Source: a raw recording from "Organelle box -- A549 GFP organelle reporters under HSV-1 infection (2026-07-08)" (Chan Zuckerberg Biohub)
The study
Live A549 human lung adenocarcinoma cells, each well carrying one GFP-tagged organelle marker, were left uninfected or infected with mCherry-tagged herpes simplex virus 1 at MOI 3 and imaged on a spinning-disk confocal every 3 h.

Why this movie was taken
It is one of 18 uninfected control fields (wells A2 and D2) for this marker, for comparison with 32 infected fields (wells B2 and C2). This field is from well A2; no virus was added. Top left: GFP-tagged TOMM20, marking the mitochondrial outer membrane, as a maximum projection that may not span the whole cell depth. Top right: label-free phase, one plane. Bottom left: the virus's mCherry channel, one plane; it would fill infected cells. Bottom right: Hoechst (DNA), one plane. There are 7 frames, at 0, 3, 6, 9, 12, 15 and 18 h after virus was added to the infected wells; 0.351 µm per pixel. Fluorescence is shown with gamma 0.7 and fixed contrast, so the brightest parts can saturate. Bleaching, drift and focus are uncorrected. Cells can move, divide or detach unseen between frames. The field was not chosen for what it shows and may be uneventful.

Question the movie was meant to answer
Without virus, what do the mitochondria, nuclei and overall cell layer do over 18 h, as a baseline for the infected wells?

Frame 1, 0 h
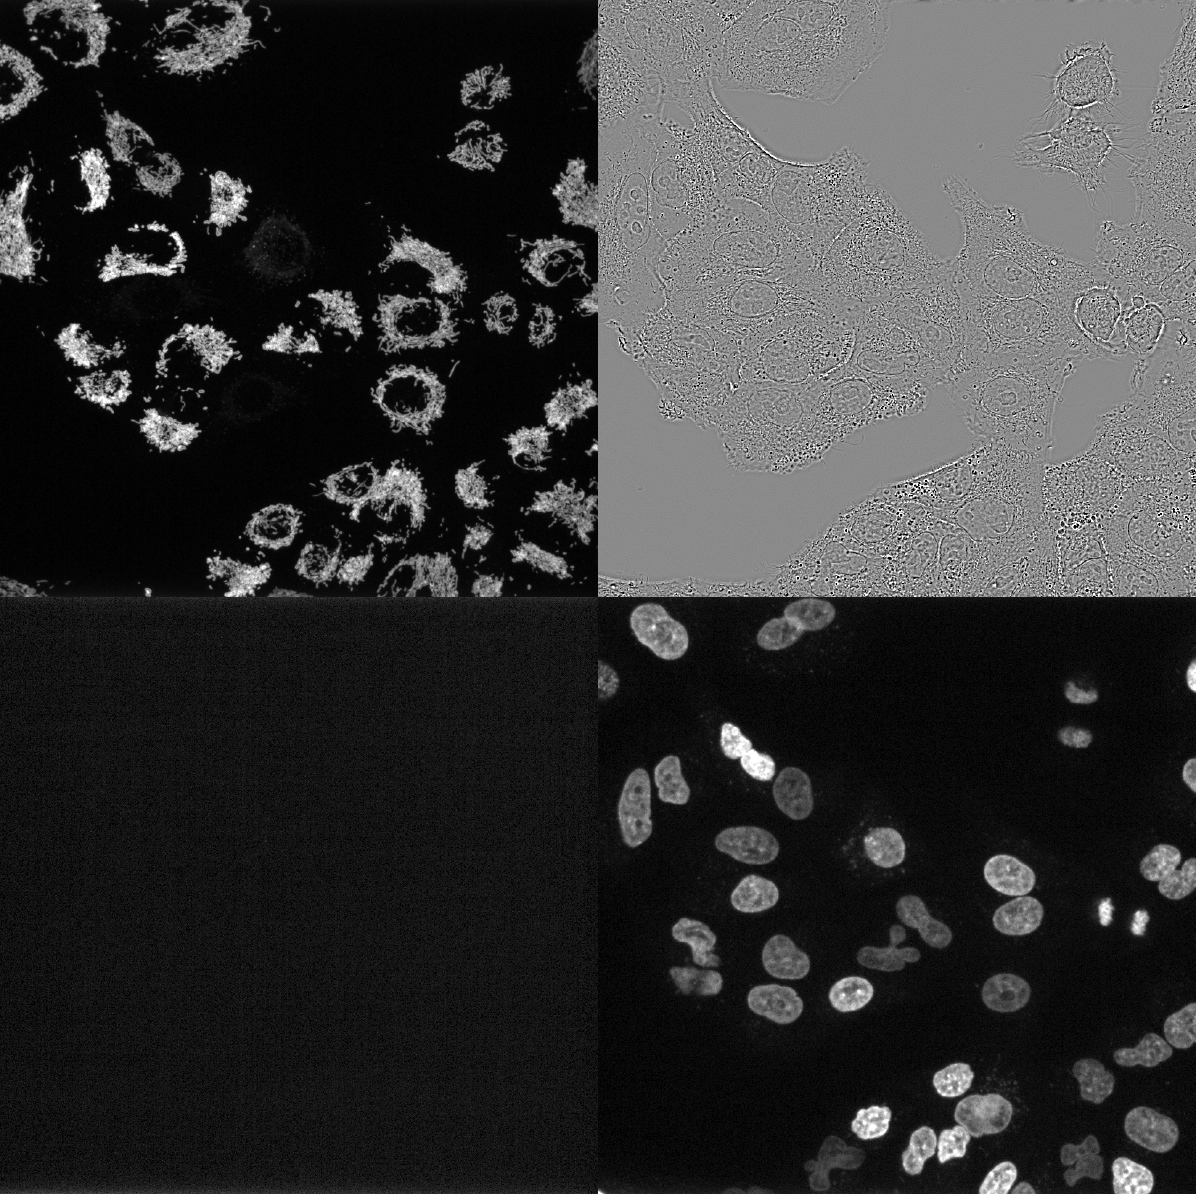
These A549 cells are growing as epithelial-like islands with open substrate between them. TOMM20 belongs to the TOM complex, which imports nuclear-encoded proteins into mitochondria, so its GFP tag outlines the outer membrane and thus mitochondrial shape and position. It does not report membrane potential or respiration. Mitochondria are normally remodelled by fusion and fission, moved along microtubules and shared between daughters at division. This uninfected field will show how much of that, plus growth and migration, occurs without HSV-1.

At the start the cells look healthy and are cycling. Mitochondria form dense networks of short rods and tubules, ringing some nuclei and capping one side of others, where they probably gather near the microtubule-organizing centre. A few nucleated cells have almost no GFP, most likely because they express little of the tag rather than lack mitochondria. One pair at the right of the large island is in late mitosis, with two compact, separated chromatin masses in rounded, adjoining daughters that have each received mitochondria. Another pair in the gap above, with small nuclei and retraction fibres, has probably just divided. Several interphase nuclei are lobed or indented, so irregular nuclear shape is part of the baseline. The mCherry channel is empty, as expected without virus.

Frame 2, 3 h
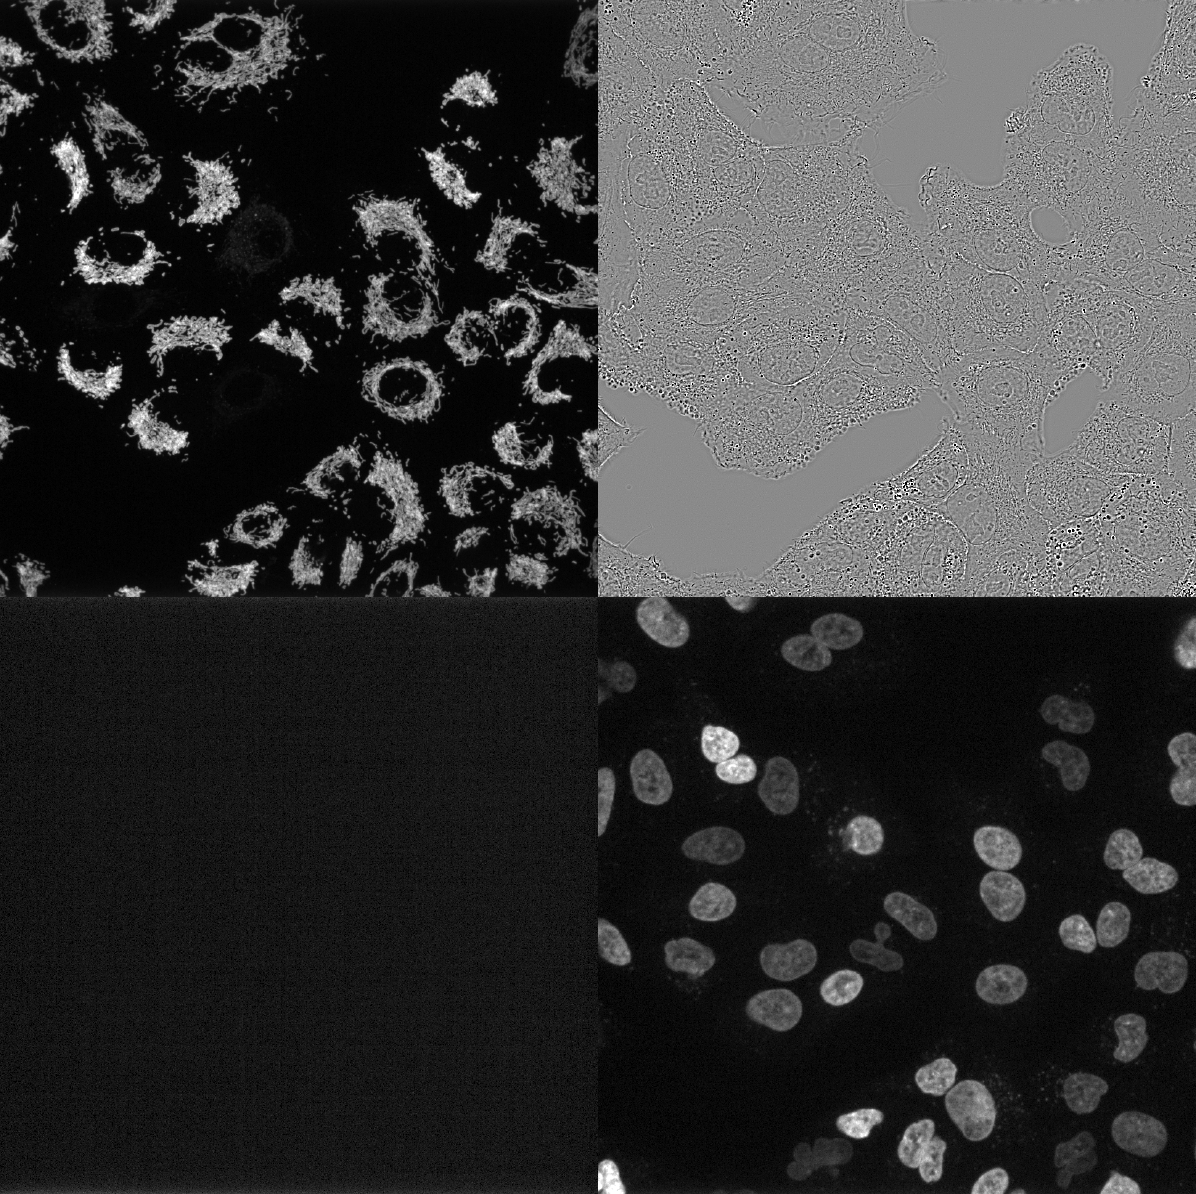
The two recently dividing pairs have returned to interphase and are spreading into the layer. In the late-mitotic pair, the compact chromatin has decondensed into two larger oval nuclei and the rounded daughters have flattened. Their inherited mitochondria now form open arcs around the nuclei. The pair in the gap has also enlarged its nuclei and traded retraction fibres for broad contacts, supporting the earlier reading of a recent division. Its spreading helps bridge the islands and leaves a small hole between cells. Elsewhere, cell edges advance and the open substrate shrinks, probably through lamellipodial crawling and spreading more than new cell number.

In many cells, mitochondria look longer and more tubular, and the arrays have loosened outward. This could reflect fusion with microtubule-based transport, or simply flatter cells and better focus. The low-GFP cells remain dim, consistent with stable differences in tag expression. One irregular nucleus keeps a small neighbouring DNA body, probably a bud or micronucleus, so this also belongs to the virus-free baseline.

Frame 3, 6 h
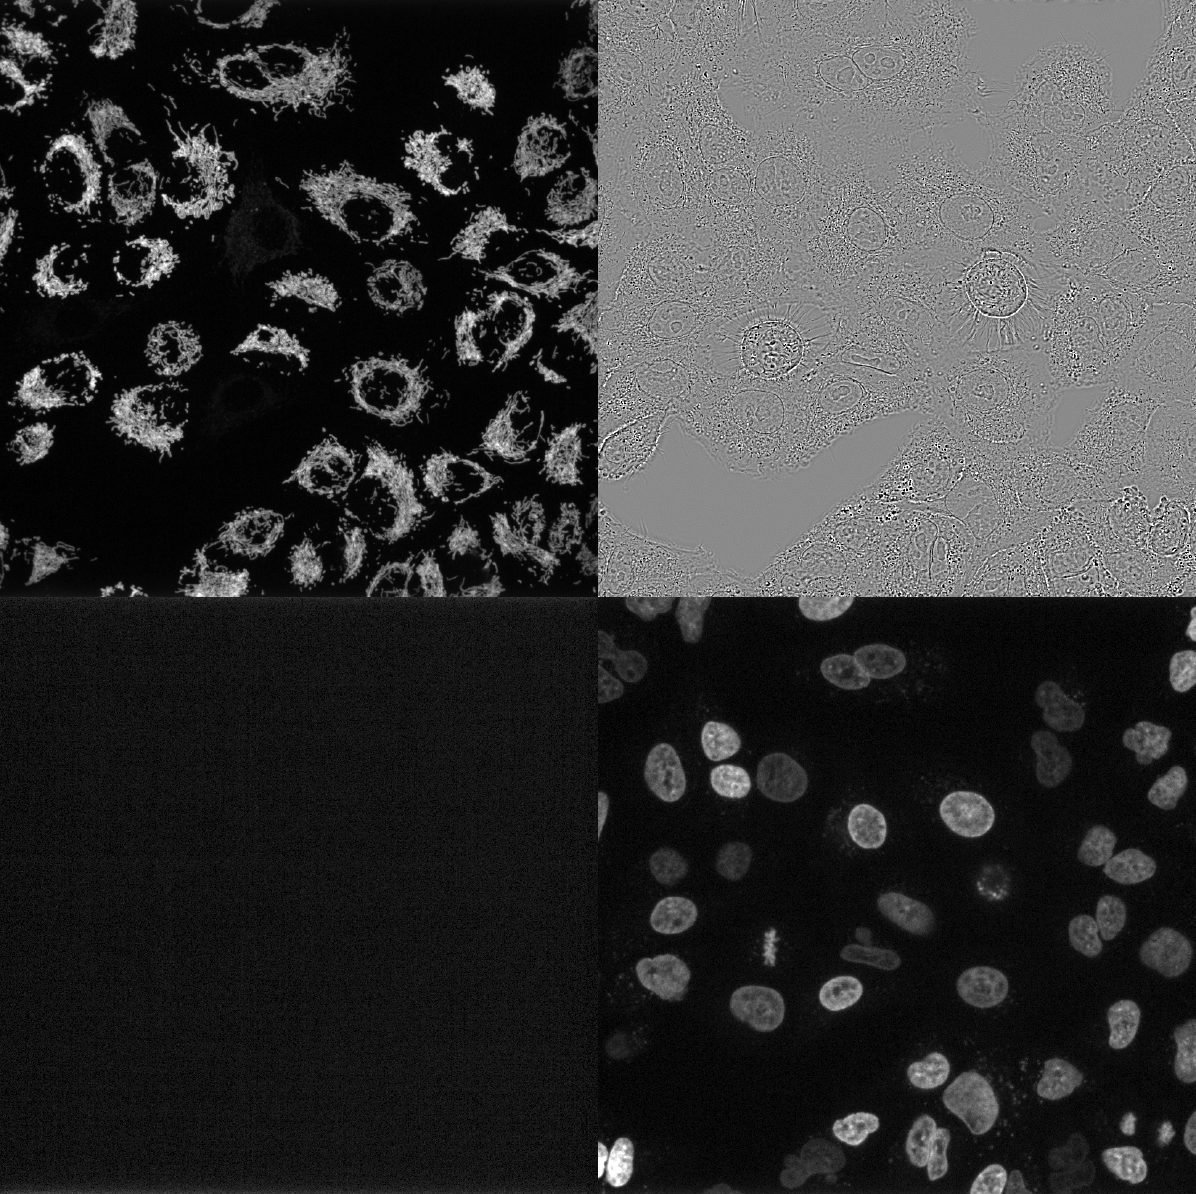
Proliferation now dominates: about four cells are in mitosis or have just divided. In the large island, one cell has rounded up on retraction fibres and aligned its chromosomes in an edge-on metaphase plate. Its one-sided mitochondrial cap has redistributed into a shell around the cleared spindle region, probably helping both daughters inherit a share. In other cells Cdk1 activates Drp1-driven fission at this stage, but here many mitochondria still look tubular. A second rounded cell, nearer the right, shows only faint, spotty DNA, probably because the single plane misses most chromosomes. Its intact mitochondria and retraction fibres favour mitosis over death.

At the lower right, one large nucleus has become two compact chromatin masses in separating daughters, each with mitochondria. On the left, one nucleus and its mitochondrial ring have been replaced by two small, dim nuclei with facing mitochondrial arcs, probably an unseen division.

Meanwhile, neighbours have closed the small hole and crept into the upper gap.

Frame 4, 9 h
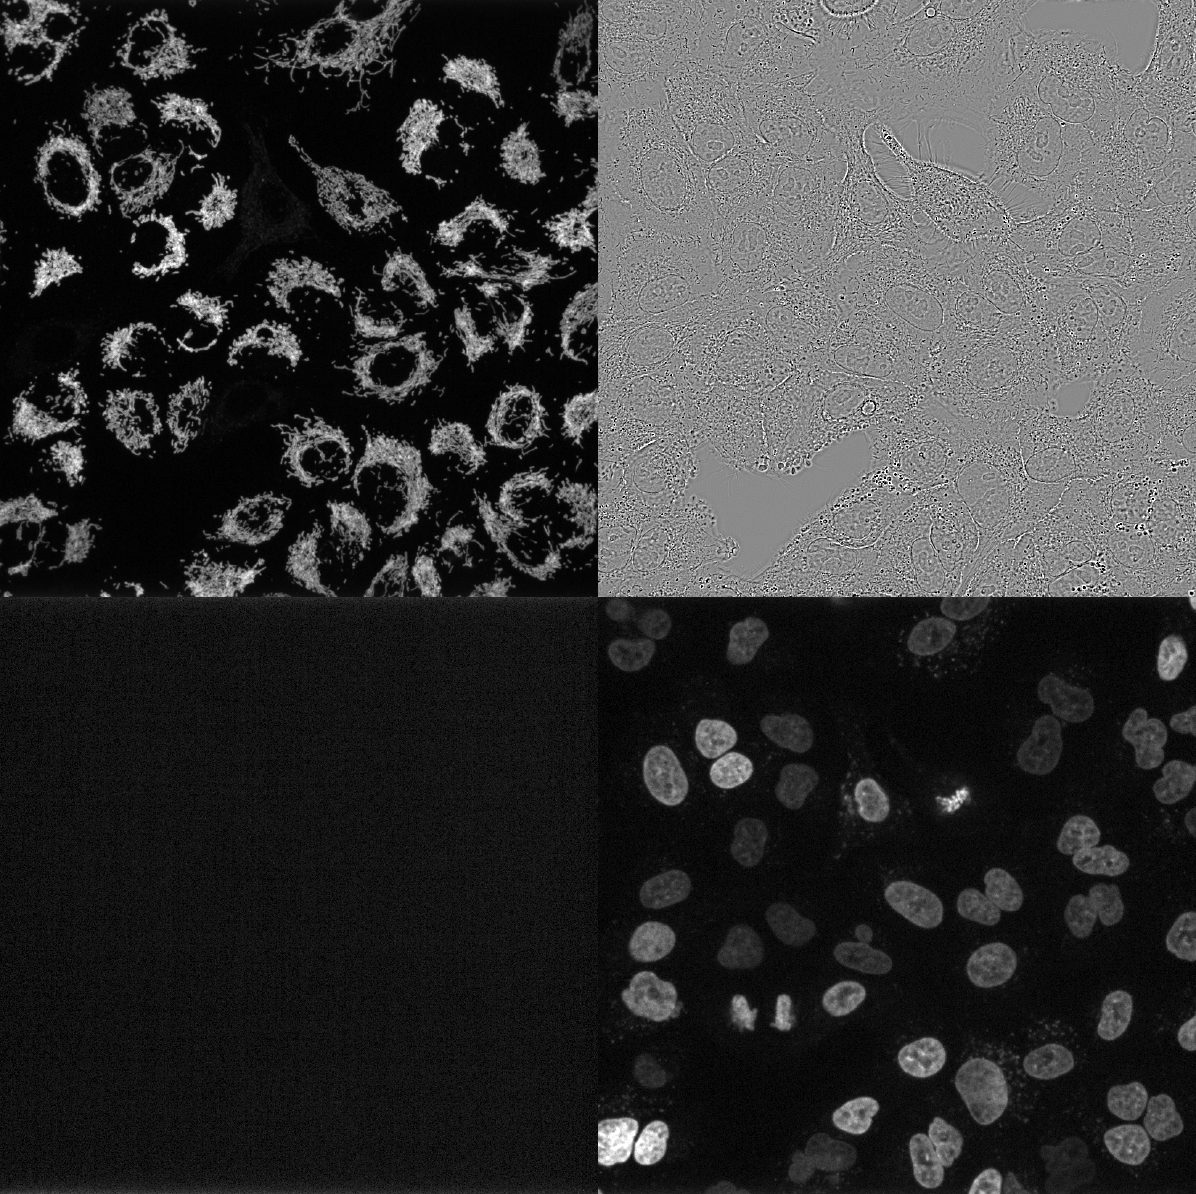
Cells complete the divisions underway at 6 h while new ones begin. The metaphase cell has become two interphase daughters, each with a one-sided mitochondrial cap, so spindle-stage dispersal reversed within 3 h. The second rounded cell also yielded two flattened, adjoining cells with normal nuclei, confirming mitosis rather than death. The lower-right daughters have decondensed too, and one large upper-left cell has probably divided unseen.

A cell near the lower gap has separated its chromosomes into two parallel masses, with mitochondria already split between the nascent daughters as short tubules. Above, a previously flat cell has retracted, leaving fibres and a mitochondria-containing tail. Its compact, uneven chromatin and lost perinuclear mitochondrial ring suggest prometaphase or early metaphase; persistent, dispersed tubules argue against death. A third cell, cut by the upper edge of the field, has rounded up on retraction fibres and is probably entering mitosis as well.

Neighbours have narrowed both large gaps, probably by spreading and migration aided by these divisions. The small DNA body persists and is still joined to its nucleus by a neck of DNA signal, as it was at 0 h, which favours a nuclear bud over a separate micronucleus.

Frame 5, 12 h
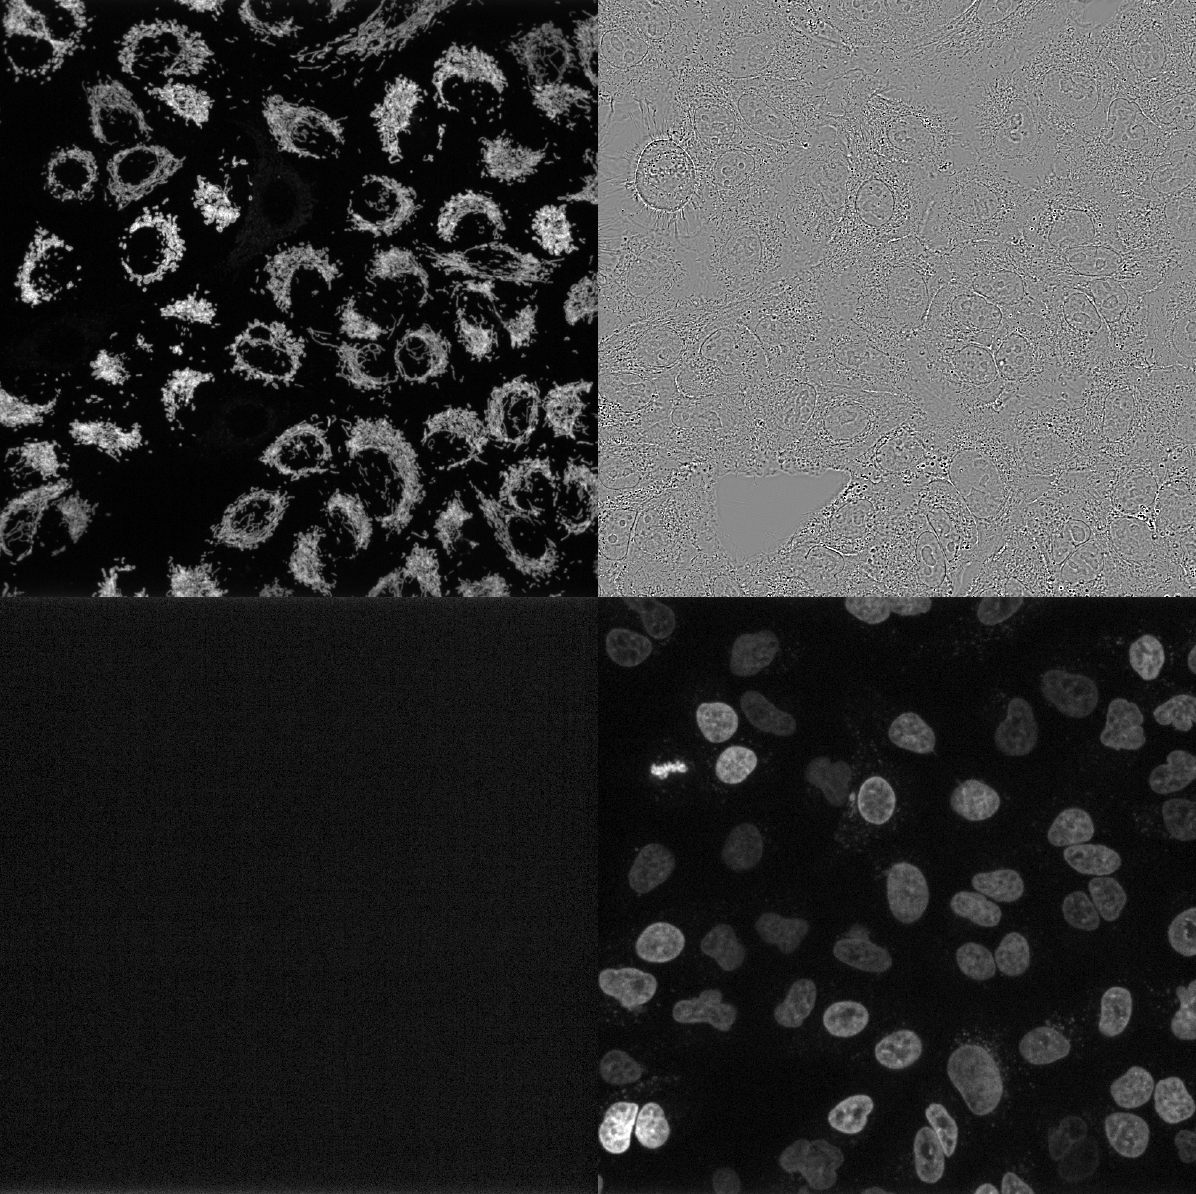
Division continues to fill the layer, and the cells in mitosis at 9 h have all finished. The cell with compact chromatin in the upper gap has become two flattened interphase daughters, each with a mitochondrial network, confirming early mitosis rather than death. The rounded cell at the upper field edge has been replaced by two adjoining nuclei. The anaphase pair near the lower gap has decondensed; one daughter has a lobed nucleus, so irregular nuclei can arise at mitotic exit. One right-central cell was replaced by two nuclei with facing mitochondrial arcs, an unseen division. At the upper left, a flat interphase cell has rounded up on retraction fibres with an edge-on metaphase plate and a shell of shorter mitochondria, consistent with mitotic fission.

Spreading neighbours have closed the small right-hand hole and all but a sliver of the upper gap, and reduced the lower gap to a triangle of about 700 µm², from about 1,100 µm² at 9 h.

Mitochondria in several brightly tagged left-side cells are short and thick, while others stay tubular. Cells in this area already had such mitochondria at 0 to 9 h, some with hollow outlines, so this looks like lasting variation between cells rather than new swelling. The small DNA body now sits close against its nucleus, still joined to it.

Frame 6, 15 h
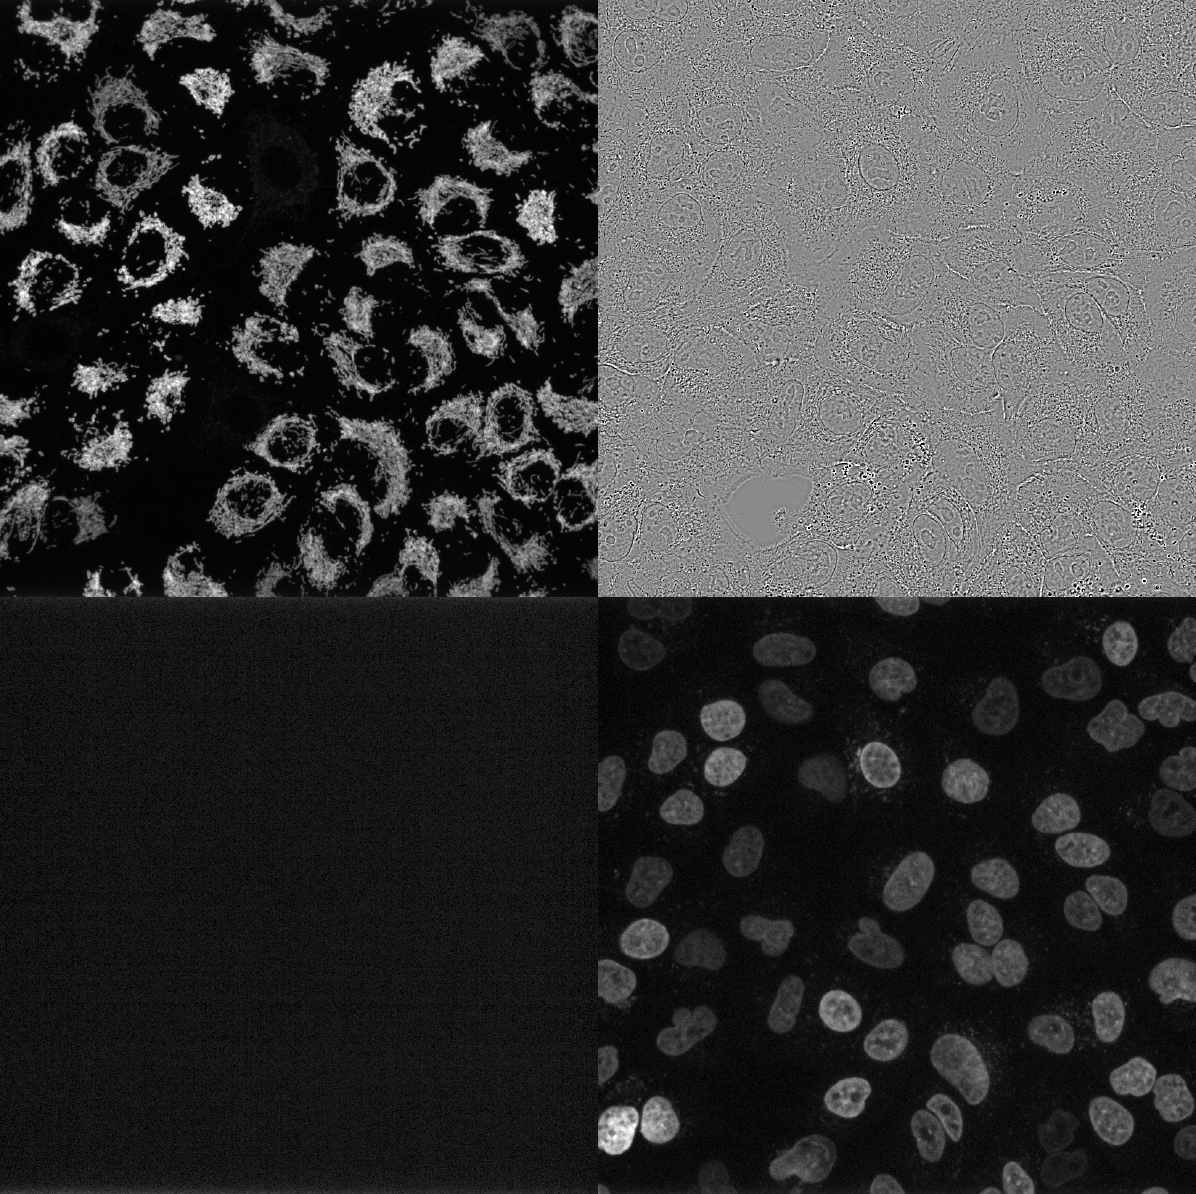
The wave of division has eased and the layer is mostly settling: no nucleus in view is clearly mitotic. The upper-left metaphase cell has divided into two flattened interphase daughters, stacked along the axis expected from its edge-on plate. Each has a mitochondrial arc on the side away from its sister, so the spindle-stage shell was shared out and repolarized within 3 h.

Cells bordering the last gap have reduced the triangle to a smaller, rounded hole, from about 700 to 300 µm². The smooth rim would suit either crawling or a contractile actin cable, and phase cannot separate them. Cells still move within the nearly confluent layer. Nuclei typically shifted about 4 to 5 µm in 3 h, but several in the upper centre moved 10 to 13 µm and one daughter of the cell that was rounding up there at 9 h moved about 20 µm. One stretched mitochondrial array at the right has contracted into an oval ring.

Some left-side mitochondria remain short and thick, with no clear overall change in width since 12 h, so nothing here shows swelling developing or reversing. The small DNA body is joined to its nucleus by a broad neck, like a lobe, which supports a nuclear bud.

